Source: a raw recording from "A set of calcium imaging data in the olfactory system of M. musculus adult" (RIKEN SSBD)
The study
In vivo two-photon GCaMP imaging of sensory neuron cell bodies, their axon terminals in glomeruli, and mitral/tufted cells in living adult mice. Activity is compared during nasal airflow (natural breathing, artificial sniffing or continuous flow) and during odors at several dilutions.

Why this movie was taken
It is one recording of many in an odor-dilution and airflow series, not chosen for what it shows. It films mitral/tufted cells in the olfactory bulb (dendrites in glomeruli, inferred). Odor (valeraldehyde 1:10000) and periodic airflow, one artificial sniff per 0.6 s, are inferred from file labels, the airflow also from the series' signals. Both panels show the same 509 x 24 µm strip. Top: GCaMP fluorescence (variant not recorded), gray. Bottom: dF/F against the mean of 41-46 s; black no change, red +30%, yellow +80%, white +150% or more, blue -25%, cyan -50%; 4 µm blur, detector offset not subtracted. Frames are 0.106 s apart, each the mean of 3 scans, covering 41.0-60.8 s of a 315 s recording. Stimulus times are not recorded; the first of six presentations is inferred at about 48 s from sampled trials of the series. No motion or bleaching correction, so movement or focus shifts can also change either panel.

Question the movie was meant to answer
Does mitral/tufted fluorescence change with periodic airflow or around the inferred odor time, and if so where, when and in which direction?

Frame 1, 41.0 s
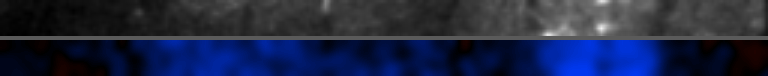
Mitral and tufted cells, the output neurons of the olfactory bulb, carry the GCaMP here, and this strip probably crosses the tufts of their apical dendrites in several glomeruli. In each glomerulus, axons of sensory neurons expressing one odorant receptor release glutamate onto these tufts, while periglomerular and short-axon cells shape the response, partly by inhibition. Depolarisation and spiking let calcium in, so GCaMP brightens, with a lag set by calcium clearance and the indicator. From other work, airflow alone can drive this pathway in about half of glomeruli because many sensory neurons are mechanosensitive (PMC13116878), and each sniff also delivers odor in a pulse. The experiment asks how the inferred 0.6 s artificial sniffs and dilute valeraldehyde act together on this output.

The first odor is inferred about 7 s away, so this is ongoing activity. Calcium sits below its 41–46 s average in a patch about 80 µm wide, the size of one typical glomerulus (median about 78 µm, PMC12686850), that overlaps the brightest dendrites and falls about a fifth below the mean. A broader neighbouring territory is more weakly low, while tissue between and beside them is nearer average. The tufts are probably caught between sniff-driven calcium rises; slow drift or a focus shift could look the same in one frame.

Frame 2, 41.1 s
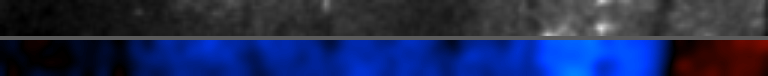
Calcium in neighbouring glomerular territories now moves in opposite directions. The tufts in the brightest patch keep losing calcium, reaching about 27% below their mean. Just across a sharp border, the last 60 µm or so of the strip rises from near average to about 8% above it. The broad, weakly low territory also falls, and the previously near-average tissue between it and the bright patch joins in, dropping to about 16% low.

The fall probably reflects calcium clearance and indicator unbinding after an earlier burst, perhaps helped by periglomerular inhibition. A rise within about 0.1 s suggests fresh depolarisation of a different group of tufts. In other work, sniff-locked glomeruli fire at different latencies, so one airflow cycle could produce both, but a single step cannot show that rhythm. The opposite signs, split at a border, argue against a uniform brightness change; local tissue movement remains possible. Odor is still not expected.

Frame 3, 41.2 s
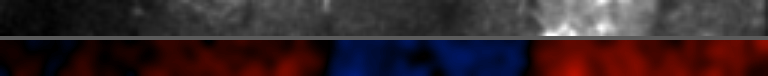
The tufts of the brightest glomerulus reverse within one frame, so a fresh calcium rise has probably begun. They go from about 27% below their mean to 13% above it, meaning GCaMP fluorescence rises by more than half in 0.1 s. That is much faster than the preceding fall, as expected when a synchronous volley of sensory input depolarises many dendrites before slower clearance follows.

The broad territory farther along also crosses to about 7% above its mean, while the tissue between the two only recovers part of its deficit. The end territory, which rose one frame earlier, stays high. This staggered order supports different latencies between glomeruli, probably within one airflow cycle, since odor is still not expected. The sharp borders and bright dendrites staying in place argue against sideways movement, although a focus shift could add to the change. Repetition near 0.6 s would be the test.

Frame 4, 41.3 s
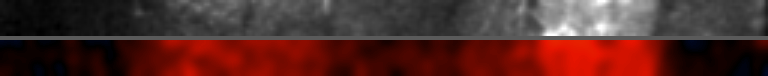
The calcium rise is now nearing its crest in the brightest glomerulus while the neighbouring territory at the end of the strip is already falling, so the two groups of tufts appear out of phase. The brightest tufts climb only about another 14 points, to about 27% above their mean, after the 40-point jump before. This slowing is expected as a brief input volley ends and clearance begins to match calcium entry.

The broad territory rises further, to about 17%, and the tissue between it and the bright glomerulus swings from about 5% below to about 10% above its mean, one frame behind. The end territory led and now drops from about +11% to near its mean. The spread of roughly 0.2 s would fit within one 0.6 s airflow cycle, probably reflecting different input timing and local inhibition. That end drop is quick, though fast GCaMPs can lose half their signal in 0.14–0.28 s (PMC10060165); a small focus change cannot be excluded from one step. Odor is still not expected.

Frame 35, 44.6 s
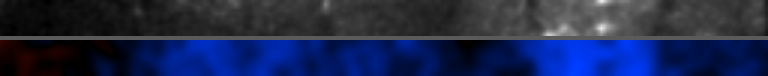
The mitral and tufted tufts are cycling between calcium rise and clearance once per airflow cycle, with no change in state three seconds on and about three seconds before the inferred odor. The brightest glomerulus crests at 41.9, 42.5, 43.1, 43.7 and 44.3 s, each time at 27–30% above its mean, and the last crest falls over 0.3 s to about 21% below. A swing this even, at the inferred 0.6 s period, strongly supports sniff-locked drive.

The neighbouring end territory again turns first, already about 7% low when the bright tufts have only reached their mean, and the tissue between the bright and broad territories is again last to fall. The repeated order points to stable input timing for each glomerulus. The fall starts gently and is steepest in the middle, so calcium entry probably tapers off before clearance takes over; periglomerular inhibition may assist it. Focus shifts are an unlikely cause, because small fixed bright spots at the borders and in the end territory stay nearly constant while the tufts around them pulse.

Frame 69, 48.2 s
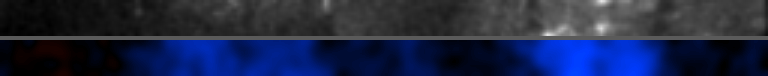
The mitral and tufted dendrites are still in the same sniff-paced state as before, with no distinct odor response up to about the inferred onset. The brightest glomerulus keeps cresting every 0.6 s at 27–31% above its mean; the crest at 47.9 s reaches about 30%, then falls within 0.3 s to about a fifth below. That crest comes 3.6 s after the one near 44.3 s, six 0.6 s cycles, which strengthens the case for airflow locking.

The order between glomeruli also holds: as the bright and broad territories decline, the tissue between them reaches its strongest rise one frame later and stays about 10% high after the bright tufts have dropped below their mean. That lag probably reflects later sensory input or different local inhibition. An odor arriving near 48 s would have had little time to reach receptors and raise calcium, so this does not show that valeraldehyde is ineffective.

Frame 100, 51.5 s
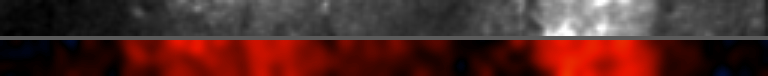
A strong, selective response, probably to valeraldehyde, rides on the sniff rhythm from 48.9 to about 50.5 s, roughly 0.9 s after the inferred onset. The broad territory jumps from its trough to nearly 90% above its mean in one frame, crests at about 100% at 49.05 s and 107% at 49.7 s, then only 43% at 50.3 s; its crests had been near 20%. About 0.1 s behind, a 60 µm wedge of the lagging tissue beside the bright glomerulus reaches about 130%, stays at least 40% high between sniffs, crests again at 94% and is back to its mean by 50.2 s. The rest of that tissue keeps its usual swing, so at least two glomeruli lie there. The dim far end responds last, about 36% at 49.4 s.

The brightest glomerulus, most driven by airflow, crests at an almost ordinary 32–33%, so its receptor probably binds this odor poorly. The end territory loses its rises and averages 7% below its mean until 50.6 s, perhaps through interglomerular inhibition, since excitation and suppression grow together in such glomeruli (PMC11908152). The stagger fits glomerulus-specific latencies spread over about 150 ms in other work (PMC6397951), though the far end is later still. Odor leaving or adaptation could explain the smaller third crest. By 51.5 s the airflow rhythm alone remains.

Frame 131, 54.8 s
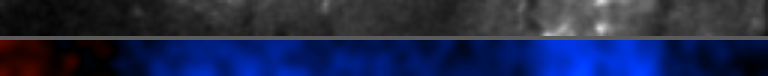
The mitral and tufted tufts are back in the airflow-paced state, and the odor-like burst of 48.9–50.5 s has no successor up to 54.8 s. The two territories that responded most strongly again swing only about 15% either side of their means, as before the odor, so their calcium was cleared within a few sniffs. The wedge beside the bright glomerulus sits some 3 points lower than before, too little to tell after-suppression from slow drift. The brightest glomerulus is at 28% above its mean at 54.4 s, then drops to about 21% below by 54.8 s. That crest follows the 47.9 s one by about 6.6 s, eleven 0.6 s cycles, so the burst did not reset its rhythm.

The end territory has its rises back and again falls first, while the tissue between the bright and broad territories falls last. The dim far end rises about 5% as its neighbours fall, which may be another input phase, though its weak signal makes it vulnerable to movement. The recovered order suggests that airflow again sets this output once the odor drive has ended.

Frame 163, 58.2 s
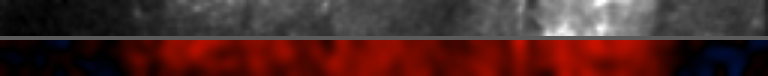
The mitral and tufted tufts are in the same airflow-paced state about 10 s after the inferred odor onset, so the brief odor-like response near 49–50 s has left no lasting change and has not recurred. The brightest glomerulus climbs from about 28% below its mean at 57.8 s to about 29% above it at 58.0 s, then eases to about 18% above. This repeats its pre-odor range, and the crest follows the one near 47.9 s by 10.2 s, seventeen 0.6 s cycles.

The order also survives: the end territory is already above its mean while the bright tufts are at their trough, and dips below it as they stay high. The tissue between the bright and broad territories rises last, probably because of later input or local inhibition; its odor-responsive wedge lags like its unresponsive neighbour, so the airflow phase of a glomerulus does not by itself mark its odor tuning here. The dim far end again runs weakly against its neighbours, which makes a separate input phase more plausible.

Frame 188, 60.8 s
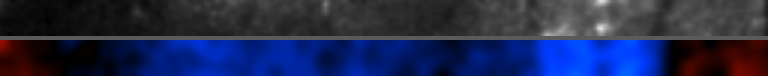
The mitral and tufted tufts end the movie still in the airflow-paced state, almost 13 s after the inferred odor onset. The brightest glomerulus crests at 60.5 s at about 30% above its mean, then falls to about a quarter below it by 60.8 s. The crest follows the one near 47.9 s by 12.6 s, or 21 cycles of 0.6 s, with its range still like that before odor.

The tissue between the bright and broad territories again peaks a frame later, and the end territory is already about 7% high when the bright tufts are low, so each glomerulus keeps its phase, probably set by its input timing and local inhibition. Fluorescence falls by more than 40% in 0.3 s, which is within reach of fast GCaMPs (half-decay 0.14–0.28 s, PMC10060165), so calcium clearance may suffice; fixed bright spots that do not pulse make focus shifts unlikely. Airflow thus sets the steady rhythm of this output, while the odor-like response stayed confined to about 1.6 s near 49–50 s and to a few glomeruli.

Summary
Mitral and tufted dendrites collect glutamatergic input from sensory axons in glomeruli, where local interneurons help shape the output. From 41.0 to 60.8 s their GCaMP signal cycles every 0.6 s, 33 times, matching the inferred airflow. The brightest glomerulus swings from about 24–30% below its mean to 21–33% above it. Neighbouring territories keep their own phases: the end territory leads by about 0.15 s, the broad territory moves with the bright glomerulus, and the tissue between them lags by 0.06–0.08 s. This probably reflects different input timing and inhibition.

From 48.9 to about 50.5 s a much larger, selective response rides on this rhythm. The broad territory, about 130 µm wide, reaches about 100% above its mean on two successive sniffs and 43% on the third. A 60 µm wedge beside the bright glomerulus follows 0.1 s later at about 130%, and the dim far end later still at about 36%. The brightest glomerulus hardly changes, and the end territory falls about 7% on average. Within a few sniffs the ordinary rhythm returns.

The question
The movie answers both parts, the odor part with one trial. Fluorescence rises and falls with the airflow period throughout, most strongly in the brightest glomerulus; the 41.0 and 41.2 s frames show the reversal and the lagging tissue.

About 0.9 s after the inferred odor time, three territories rise far above their airflow crests, one dips and the rest continue. The 49.5 s frame shows the wedge and the far end still bright between sniffs while the bright glomerulus is at its trough. The timing and selectivity make valeraldehyde the likely cause, but the onset was not recorded and no blank trial is shown.

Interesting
1. The glomerulus most driven by airflow hardly responds to the odor, while the territories that respond most strongly have weaker airflow swings. Airflow drive and odor drive may depend on different receptor properties. Confidence in the pattern is high, in the cause low. Several odors at several airflow rates would test it.

2. Tissue that moved almost as one under airflow splits at the odor: a 60 µm wedge more than doubles its fluorescence while the 70 µm beside it stays in its usual cycle. These are probably two glomeruli with similar airflow latency but different receptors. Confidence is fairly high; sensory axons labelled by receptor would settle it.

3. The wedge stays at least 40% high between the first two odor sniffs, whereas the broad territory falls back to within a few percent of its mean. Longer firing, slower calcium clearance or weaker inhibition in the wedge could do this. Confidence in the difference is high, in its cause low. Comparing sensory terminals with tufts would show whether it arises in the nose or the bulb.

4. The end territory loses its rises while its neighbours respond. Interglomerular inhibition is one explanation, reduced sensory input another. Confidence is moderate to low on one trial; averaging the six presentations and blocking GABA receptors would test it.

Focus shifts are an unlikely source of either signal, because small fixed bright spots keep nearly the same brightness above their surroundings through the sniffs and the odor period.

